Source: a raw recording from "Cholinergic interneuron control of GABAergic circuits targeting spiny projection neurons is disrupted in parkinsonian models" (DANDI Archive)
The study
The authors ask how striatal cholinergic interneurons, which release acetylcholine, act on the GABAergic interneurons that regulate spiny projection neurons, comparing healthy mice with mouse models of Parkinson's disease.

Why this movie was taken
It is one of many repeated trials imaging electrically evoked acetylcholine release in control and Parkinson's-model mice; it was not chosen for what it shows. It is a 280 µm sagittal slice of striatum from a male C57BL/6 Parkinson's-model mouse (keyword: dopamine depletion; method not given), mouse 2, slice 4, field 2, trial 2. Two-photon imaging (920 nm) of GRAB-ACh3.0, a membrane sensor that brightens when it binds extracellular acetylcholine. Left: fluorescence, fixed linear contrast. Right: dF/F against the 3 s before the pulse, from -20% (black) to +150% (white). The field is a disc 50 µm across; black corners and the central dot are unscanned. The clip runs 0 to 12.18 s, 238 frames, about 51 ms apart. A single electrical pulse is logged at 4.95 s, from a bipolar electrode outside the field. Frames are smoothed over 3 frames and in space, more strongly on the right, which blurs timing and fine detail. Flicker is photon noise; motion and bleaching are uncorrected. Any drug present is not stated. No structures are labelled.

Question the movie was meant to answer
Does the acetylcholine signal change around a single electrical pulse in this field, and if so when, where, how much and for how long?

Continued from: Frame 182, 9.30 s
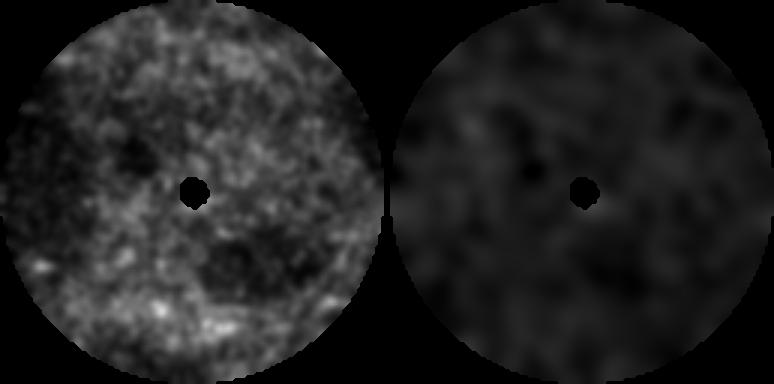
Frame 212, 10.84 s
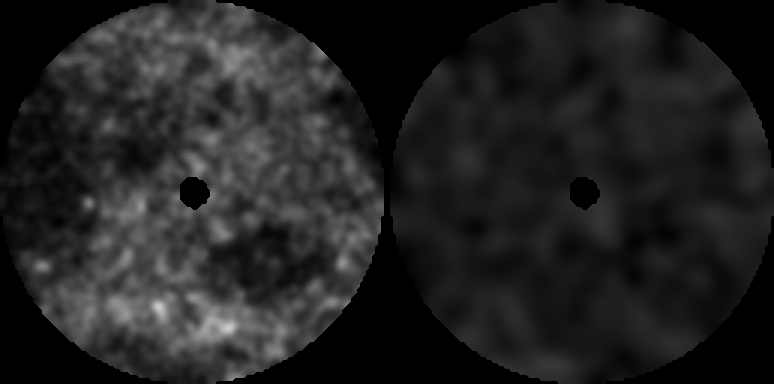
The neuropil stays at its resting level from about 4.35 to 5.9 s after the pulse, with no delayed acetylcholine release and no sustained fall. GRAB-ACh3.0 remains within a few percent of zero dF/F over most of the field, so any tonic release and cholinesterase breakdown probably stay in balance, although silent axons would still look the same.

A faint rise beside the large sensor-poor area appears at 9.30 s and again at 10.33 s within a couple of micrometres, but fades between, and a weaker one at 10.84 s lies several micrometres away. A spontaneously active varicosity could do this, but few photons there make noise the likelier cause. The dips I described around the small central sensor-poor patch now also appear elsewhere, which weakens any local meaning.

The sensor-rich spots remain about as bright as before the pulse, so bleaching or sensor loss is unlikely to explain the transient's fast decay or to hide a large late response.

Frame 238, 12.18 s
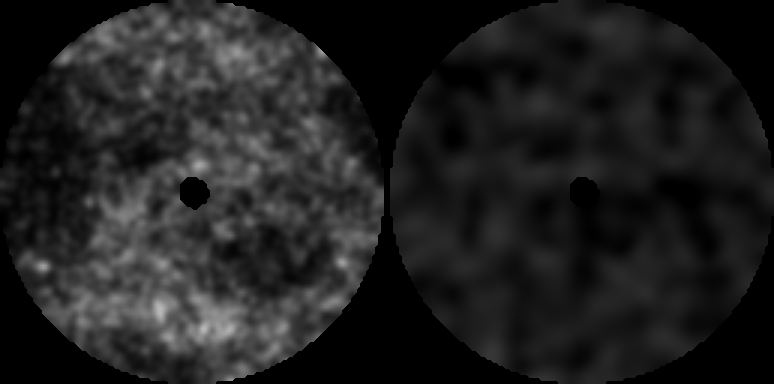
The neuropil stays at its resting level to the end of the recording, about 7.2 s after the pulse, with no late acetylcholine release or sustained undershoot. GRAB-ACh3.0 ends about 3% below its level just before the pulse, a slow field-wide loss that continues the pre-pulse fading and is probably bleaching. A faint rise beside the large sensor-poor area returns at 11.72 s within about a micrometre of the one at 10.33 s. An active varicosity remains possible, but few photons there make noise the likelier cause, and a rise nearly as strong was present at 0.31 s. The scattered dips in the last frame cannot be followed further and are no stronger than earlier noise.

In this field, then, one pulse evoked one acetylcholine transient: nearly field-wide, averaging about +65% dF/F in neuropil and +90 to 100% in its strongest patches, peaking about 0.1 s after the pulse, halving roughly every 0.25 s and lost in noise by about 1.3 to 1.5 s. Near-synchronous release from many cholinergic varicosities, then cholinesterase breakdown and dilution, explains this best. These dopamine-depleted terminals can clearly release acetylcholine, but whether they release more or less than healthy ones needs control slices.

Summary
Striatal cholinergic axons form a dense mesh that releases acetylcholine onto surrounding neurons, and cholinesterase breaks it down. From 0 to 4.83 s the neuropil showed no release above noise, although steady tonic acetylcholine would be hidden in the baseline and the sensor faded slowly by about 6 to 7%, probably from bleaching. After the pulse at 4.95 s, GRAB-ACh3.0 brightened across nearly all the sensor-rich neuropil. The faint rise at 4.88 s is probably smoothing carrying the response backward. The signal climbed through 4.93 and 4.99 s and peaked at 5.04 s, averaging about +65% dF/F in neuropil, with patches near +90 to 100%. It then fell throughout the field, halving roughly every 0.25 s: about +47% at 5.19 s, +20% at 5.50 s, +7% at 5.76 s, and lost in noise by about 6.2 to 6.4 s. Near-synchronous release from many varicosities, followed by breakdown, dilution and sensor unbinding, is the likeliest explanation. No second release or clear undershoot followed up to 12.18 s.

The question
Yes: acetylcholine signal rises once, just after the pulse. This movie answers clearly that a change occurs, and approximately how much and for how long. Frames from 4.93 to 5.04 s show the rise, 5.04 s the average peak near +65%, and 5.09 to 6.22 s the return toward baseline, lasting about 1.3 to 1.5 s. Sensor-rich neuropil responds throughout; the oval and the large sensor-poor area respond less. Exact onset and spatial order are only partly answered. The centre led the rim, but other fields, including a control, rose in the same order, so a rim-to-centre scan probably explains most of it. One trial cannot show how dopamine depletion or any drug shaped the response. Two control fields gave smaller or similar peaks (about +23% and +62%), and three other Parkinson's-model fields larger ones (about +100 to 122%), too few to compare groups.

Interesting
1. The oval and large sensor-poor area respond less, but part of this is the map's damping of dim regions. The undamped fluorescence rises about 39% and 47% there, against 65% in the neuropil. Non-responsive background light could account for the remainder; truly lower acetylcholine is possible. Confidence: high for a difference, low for its cause. Test: label cell bodies and fibre bundles, subtract background and apply saturating acetylcholine.

2. The signal decays with a time constant near 0.38 s (half-life about 0.26 s), much faster than the 3.7 s switch-off a review lists for this sensor [PMC8069469], so that value does not limit it here. Cholinesterase probably helps set the rate: its inhibition prolonged this sensor's signal in other striatal slices [PMC13449880]. Decay is faster near the centre (about 0.22 s) than at the rim (0.28 s), more than scan order predicts. Confidence: high for the rate, low for what limits it. Test: partly inhibit cholinesterase, and measure sensor unbinding in the slice at the same temperature.

3. No clear undershoot follows once the slow fading is allowed for, so any pause in tonic release is weak, unsynchronised or hidden. Confidence: moderate that no field-wide dip above about 1% occurs, low for the firing behind it. Test: average trials with unstimulated controls, block muscarinic receptors to measure tonic acetylcholine, and record cholinergic firing.

